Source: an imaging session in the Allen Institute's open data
# A motor cortex neuron that fires for a lone lick but hardly for a drink

A mouse can lick a spout in two ways. It can drink, with the tongue cycling six or seven times a second. Or it can reach out once, touch the spout and pull back, as if checking for water. The neuron at the centre of this session, 125 µm deep in primary motor cortex, told the two apart. It burst as the tongue reached out for single licks and stayed nearly quiet during drinking.

This mattered because the cell had been wired to the spout. In a brain–computer interface task, its fluorescence pulled water towards the mouth, and the spout arrived more than twice as fast late in the session as early on. That looks like learning. Yet the cell's activity had not grown. The image had brightened against a fixed threshold. The same drift delayed the start of each new trial, and the mouse filled those waits with hundreds of lone licks. An accident of the task thus revealed what the neuron responds to.

## The circuit and the task

Other work places the rhythm of licking in a pattern generator in the brainstem reticular formation, which drives the tongue's motor neurons. Voluntary control of the tongue also needs motor cortex (background in J Physiol, 2025, PMC11870073). Cortex therefore need not command each lick in a bout, and can act when a movement has to be started or aimed.

The interface task asks whether a mouse can raise the activity of one chosen cortical cell, the conditioned neuron. In a study of this task, layer 2/3 cells increased their activity within tens of trials, and the conditioned neuron changed more than its neighbours (bioRxiv preprint, 2026, PMC12991118).

Here, a five-month-old female sat head-fixed in a tube. Each trial began with the spout withdrawing, followed 0.19 s later by a tone. Whenever the conditioned neuron's fluorescence exceeded a threshold, the spout stepped closer. If it covered 7 mm within 10 s, a lick released water. The spout then stayed in reach, and no new trial could start until the mouse had been given 2 s to drink and the cell had stayed below threshold for half a second.

After 22 opening trials, all rewarded, the threshold was raised slightly. It was then held fixed for 44 minutes, in which the mouse earned water on 185 of 186 trials. The results come from this main block. "Early" means its first 50 trials and "late" its last 50 complete ones.

The mouse carried the red calcium indicator jRGECO1a under the Thy1 promoter, so the cells are probably pyramidal neurons of upper layer 2/3. It had also received a virus near the locus coeruleus, but no trace can be identified as a noradrenergic axon. Of 19 regions followed at 19 frames per second, six behaved like active cells: the conditioned neuron and five neighbours. The other 13, mostly much smaller than a cell body, had few or no clear calcium events and served as gauges of tissue movement. Some may be lysosomes, where this indicator is known to collect (Dana et al., 2018, PMC6181368). Signal sizes below are percentages of resting fluorescence, and ± gives the standard error.

## 1. The conditioned neuron bursts with lone licks

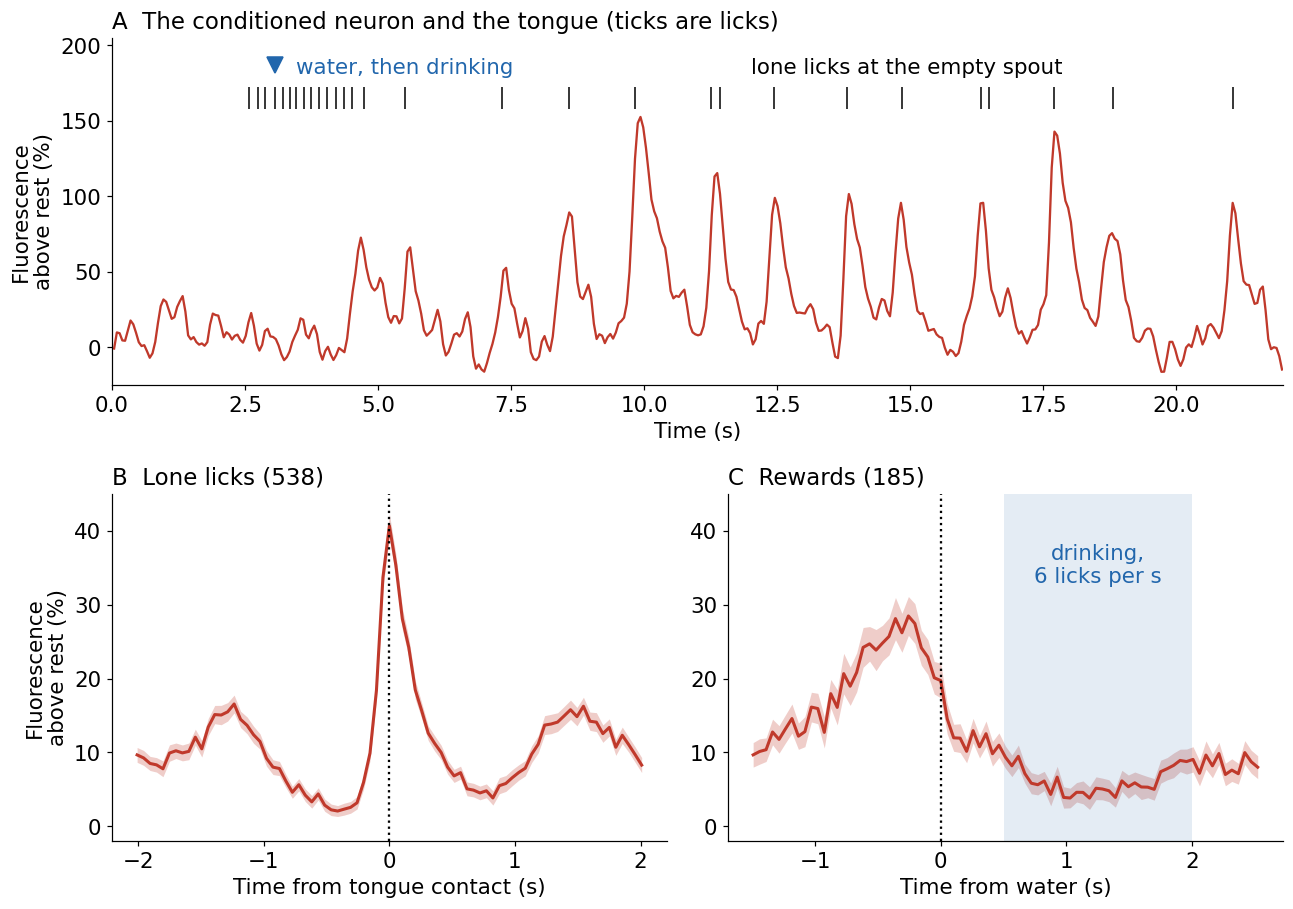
After finishing a drop, the mouse kept touching the empty spout with one or two licks at a time. These touches had a slow rhythm of their own, with a median interval of 1.46 s and half of all intervals between 1.23 and 1.85 s. The waits contained 799 touches. Of these, 538 were lone licks, with no other lick within half a second.

The conditioned neuron brightened by 32 ± 1% around a lone lick, briefly reaching about 40%, whereas licks shifted to arbitrary times gave changes within about 2% of zero. Its signal rose on 93% of lone licks. The rise began 0.15 to 0.2 s before the tongue touched the spout, peaked at contact and fell by half in about 0.18 s. That decay is close to the 0.11 to 0.18 s reported for Thy1-jRGECO1a mice (Dana et al., 2018), so the underlying firing was probably a brief burst, largely over by contact. Panel A shows a particularly strong run of these bursts, and panel B the average.

Between trials, the cell could have passed for spontaneously active. But 120 of its 133 large events in those periods, or 90%, peaked at a lick, although the moments around licks made up only 29% of the time.

Licking also shakes the brain, and the small regions brightened or dimmed by up to about 15% at contact. Their changes were briefer and smaller than the neuron's. Allowing for everything they could predict reduced its response only from 32% to 29%.

Because the burst leads contact, touch of the tongue on the spout cannot be its trigger. The tissue was already moving 0.1 s before contact, however, so most of the rise overlapped the reach. The burst could be a command, a copy of one, or feedback from the opening jaw. It could also belong to an accompanying whisker or forelimb movement.

## 2. The same cell nearly ignores drinking

From 0.5 to 2 s after water arrived, the mouse licked 6.2 times a second. Had each lick produced a lone-lick burst, the bursts would have summed to hold the cell about 80% above rest. It averaged 6%, against 2% during lick-free waiting (panel C above, where the hump before water is the activity that brought the spout in). Measured in the same way at tongue contact, it stood 34% above rest for a lone lick and 6% for a lick within a drink. Lone licks gave the larger signal in 107 of the 116 trials that contained both.

Part of this contrast goes with recent water, after which even the lone-lick burst was weaker. But the preference survived at comparable times. From 2 to 4 s after water, the cell stood 21% above rest for lone licks and 9% for licks in the middle of a run. Later in the wait the figures were 35% and 18%. More licking also bought little more response. A double lick produced a rise of 30%, about the same as a single one though slightly longer, and the start of a longer dry run produced 21%.

This fits a division of labour, with cortex taking part in launching a movement and the brainstem sustaining the rhythm. The preference is not a general rule of cortex, however. In the neighbouring anterolateral motor area, pyramidal cells on average fired more for multiple licks than for single ones (Giordano et al., 2023, PMC10255067). This cell's input may arrive mainly when a reach is started, or inhibition may build during a bout.

## 3. The burst is weak after a drink and fades late in the session

The lone-lick response was 17% from 2 to 4 s after water, 27% from 4 to 6 s and 34% thereafter. Touches after 6 s outdid those before 4 s in 39 of the 50 waits that contained both. Drinking may leave the cell inhibited for several seconds, or the first touches may be a gentler movement that mops up the drop.

Across successive quarters of the main block, the response was 28%, 43%, 33% and 23%, while activity during drinking was 8%, 8%, 2% and 2%. The cell thus kept its preference throughout. The first quarter is low largely because two thirds of its lone licks came within 4 s of water. For licks more than 6 s after water, the response fell from 46% in the second quarter to 24% in the last. It was already present in the opening trials, at about 18% over 22 single or double licks, so this session's training is unlikely to have created it.

From lick to lick, the middle 80% of responses ranged from 2% to 71%, a spread that includes measurement noise. Strong bursts came in short runs. The sizes of bursts less than 2 s apart correlated at 0.26, those 2 to 8 s apart at about 0.15, and those further apart hardly at all. Size was unrelated to how long the tongue stayed on the spout. No other region shared these fluctuations appreciably, as all correlations were under 0.1. A plausible guess is that the cell's own input or excitability varies over a few seconds. It might equally follow something unmeasured about the lick, such as its direction.

## 4. Neighbouring cells fire at other moments of the lick

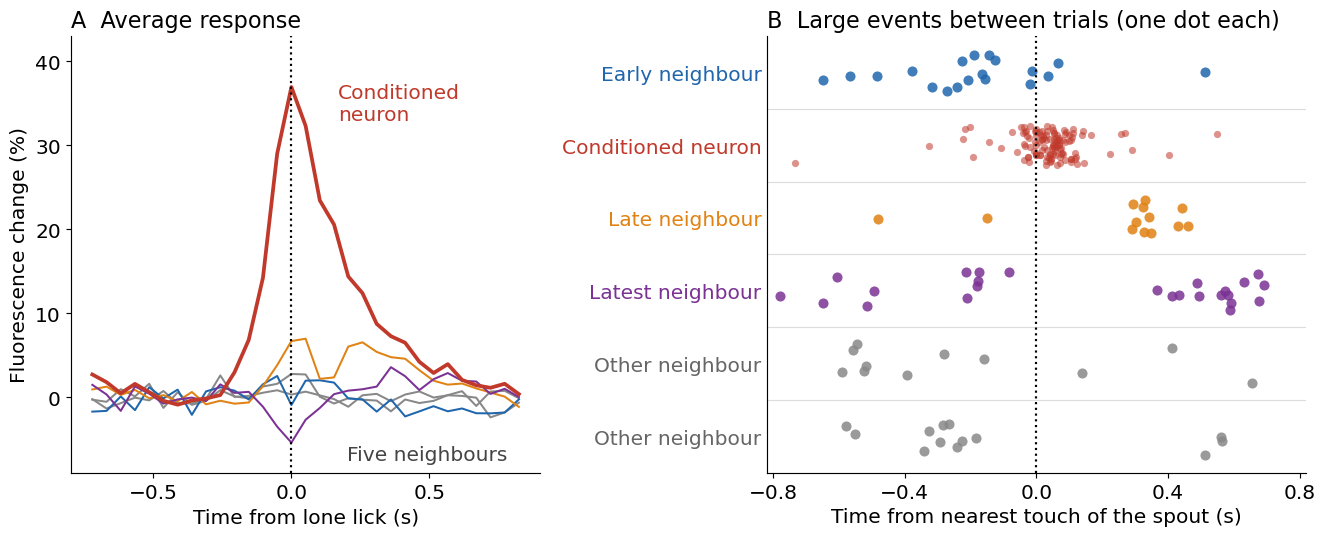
The five neighbours were sparsely active, with 0.3 to 1.6 large events per minute against 4.2 for the conditioned neuron. None had a comparable lone-lick response, and the strongest brightened by about 5% (panel A). Once tissue movement was allowed for, no pair among the six cells correlated by more than 0.07 in either direction. Photon noise makes such correlations underestimates, but the conditioned neuron's bursts were clearly no general flash of the surrounding tissue.

Only 12 of the neighbours' 113 large events between trials, or 11%, peaked in the moments around contact, against 29% by chance. Yet 62% fell within half a second of a lick, as many as chance would predict. Three of the cells favoured moments of their own (panel B). One peaked about 0.2 s before contact, another 0.35 s after it and a third 0.55 s after it. A 0.3 s window chosen on half of each cell's events caught 45% of the other half, against 16% by chance. The timing held when smaller events were counted or tissue movement was allowed for. The remaining two cells leaned towards the half second before contact, less reliably.

Nearby cells may therefore mark different stages of the same act, such as preparing, reaching and drawing back. This rests on only 15 to 32 events for each of the three, and on most licks they had no large event. Inhibition could sharpen such timing, as fast-spiking interneurons in anterolateral motor cortex fire earlier and longer than pyramidal cells around spontaneous licks (Giordano et al., 2023). That mechanism is a guess here.

## 5. Withdrawal of the spout triggers a second kind of burst

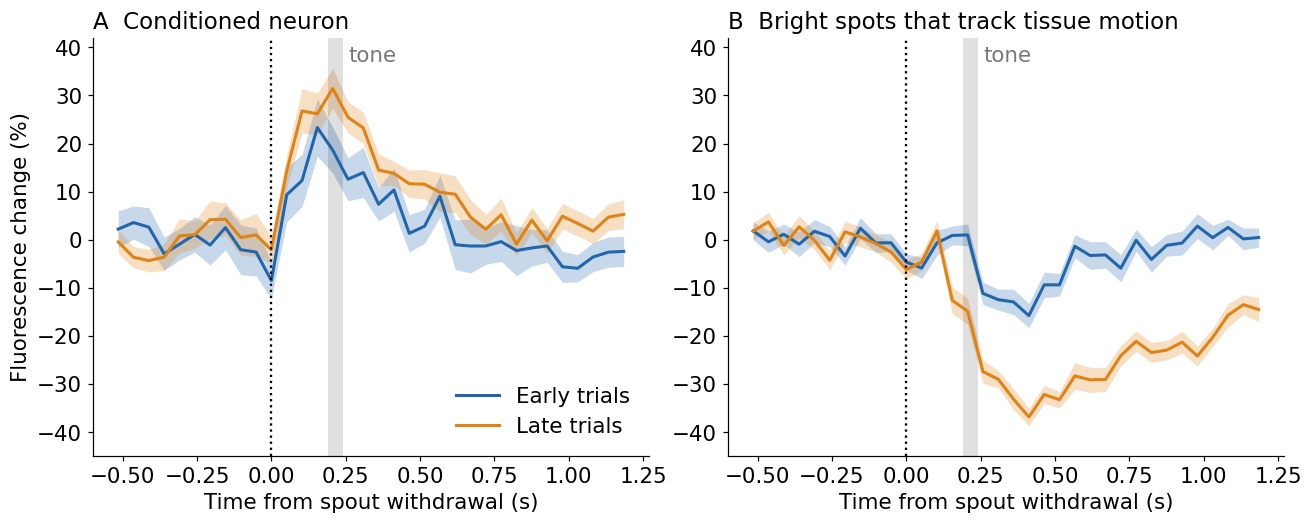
The conditioned neuron also responded at the start of a trial. Its fluorescence began rising within about 0.1 s of the spout's withdrawal, before the tone sounded, and peaked at 0.15 to 0.2 s. The rise averaged 24 ± 2% and was positive on 82% of trials. In size and brevity it resembled the lone-lick burst.

The brain moved too. Eight motion-sensitive spots dimmed briefly by about 9% in the first 0.05 s, just ahead of the neuron's rise. Their main dimming peaked at about 0.4 s, when the neuron's signal was already falling. It grew from 12% in early trials to 32% in late ones, which suggests an increasingly vigorous bodily reaction. The neuron's burst showed no reliable trend (19 ± 4% early and 28 ± 4% late, with a correlation of 0.08 with trial number). Allowing for movement left 21% of the 24%. The burst was faint in the 22 opening trials, at 5 ± 4%, so it may have strengthened between the two blocks.

The burst fell just where it could help. Larger bursts were followed by faster arrivals, with a correlation of −0.57 after allowing for time in the session. On the 31 trials finished in under a second, the cell averaged 58% above rest in the half second after withdrawal, compared with 17% on the rest. The wiring of the task guarantees some such link. What it shows is that the fastest successes drew on a reaction that began before the official cue.

The short delay suggests a startle or sensory input, from the sound of the motor or the spout moving past the whiskers. A tongue movement is also possible, because licks went unrecorded for half a second before each withdrawal and would have missed the spout after it. A speculation that would unite both bursts is that the cell helps orient the mouth towards the spout.

## 6. Trials became faster because the image became brighter

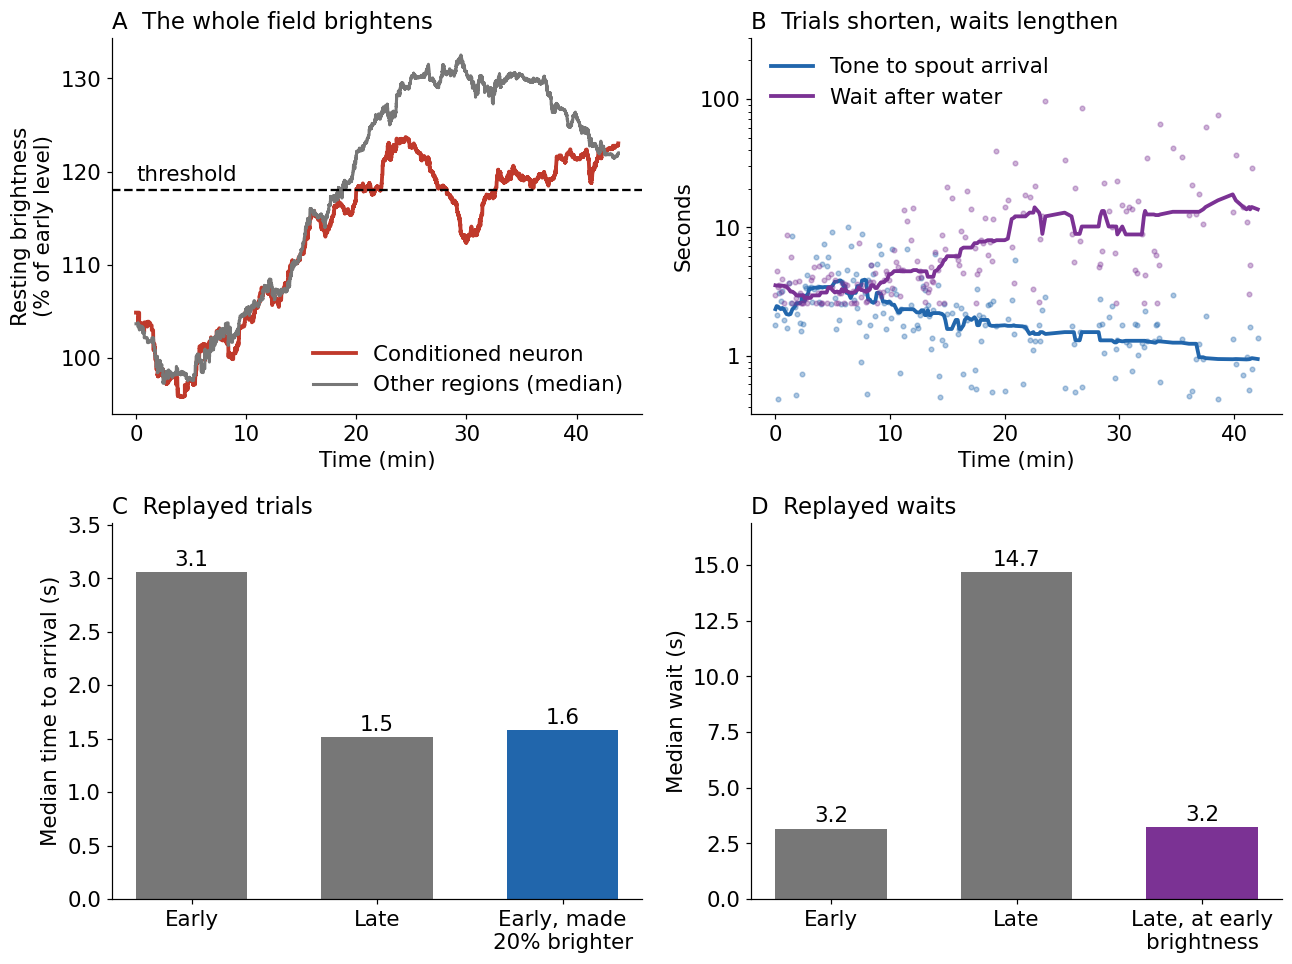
The median time from tone to spout arrival fell from 2.9 s in early trials to 1.3 s in late ones. The conditioned neuron's activity did not rise to match. In the first second after the tone it averaged 13% above its current resting level early and 14% late. In the last second before arrival it actually fell, from 30% to 15%. Less activity was now enough to bring the spout in.

What rose was the resting level, by about 20% (14 to 23%, depending on which moments count as rest). Sixteen of the other 18 regions also brightened, and the median change across all 18 was 28%. They included spots with no calcium events, and their average followed the neuron's slow course with a correlation of 0.95. A change in the optics or the indicator is therefore much more likely than a rise in steady firing, though the cause is unknown. The neuron's noisy resting signal exceeded threshold on 9 to 17% of frames early and 54% late.

Replaying the recorded fluorescence through a model of the spout's rule reproduces individual trial times well, with a correlation of 0.92, and gives medians of 3.1 s early and 1.5 s late. The early activity, simply made 20% brighter, gives 1.6 s. Brightening alone thus accounts for nearly all of the improvement. By the late trials even the resting signal, scrambled in time, would have brought the spout in every time, in about 2.3 s. Early on it would have needed 5 to 11 s, again depending on what counts as rest. The near-perfect success rate says little about skill.

A small neural contribution remains possible. Trials kept shortening somewhat after the brightening levelled off, and late trials were a little faster than replays of activity taken from the waits (1.5 against 1.8 s). But the cell shows nothing like the roughly twofold growth in activity reported when mice learn this task. With reward almost guaranteed, the circuit probably had little reason to drive it harder.

## 7. Between trials, the cell worked against the mouse

The task required the neuron to be active during a trial and then quiet before the next. Brightening eased the first demand and made the second much harder. The median wait from water to the required half second of quiet grew from 3.1 to 12.5 s, and the final wait was still running after two minutes when the session ended. Despite its faster trials, the mouse's income fell from 7.0 to 2.6 rewards per minute. It had not lost interest: it collected water a median of 0.07 s after the spout arrived, both early and late.

Drift explains this as well. A replay of the waiting rule gives 14.7 s for late trials, but only 3.2 s when the same activity is returned to its early brightness.

The mouse's checking probably made matters worse, because each touch came with a burst that could restart the clock. Removing the average burst from every touch roughly halves the replayed late wait. In the 107 waits longer than 4 s, only 11 touches fell in the half second whose activity decided the end of the wait, where 29 would be expected. The mouse nevertheless kept touching the spout about once every two seconds of waiting, from the first quarter to the last. Checking for water was helping to postpone the water, and the habit did not fade within 44 minutes.

## What this one session supports

In one mouse, a superficial motor cortex neuron marked discrete licks and the sudden departure of the spout, while largely ignoring rhythmic drinking. Five nearby cells did not share its bursts, but three had rare events timed just before or after the same licks. The experimenter chose these cells, so they give no estimate of how common either pattern is. Pupil size, body movement and the mouse's training history were not available, and the recording made before the task left no cell traces.

The wider lesson is that a conditioned neuron can already have a role when it is connected to a machine. This one was tied to an action directed at the very spout it controlled. Whether a mouse facing a harder threshold would exploit that tie, by reaching with its tongue to drive the cell, is a question this session raises but did not test.

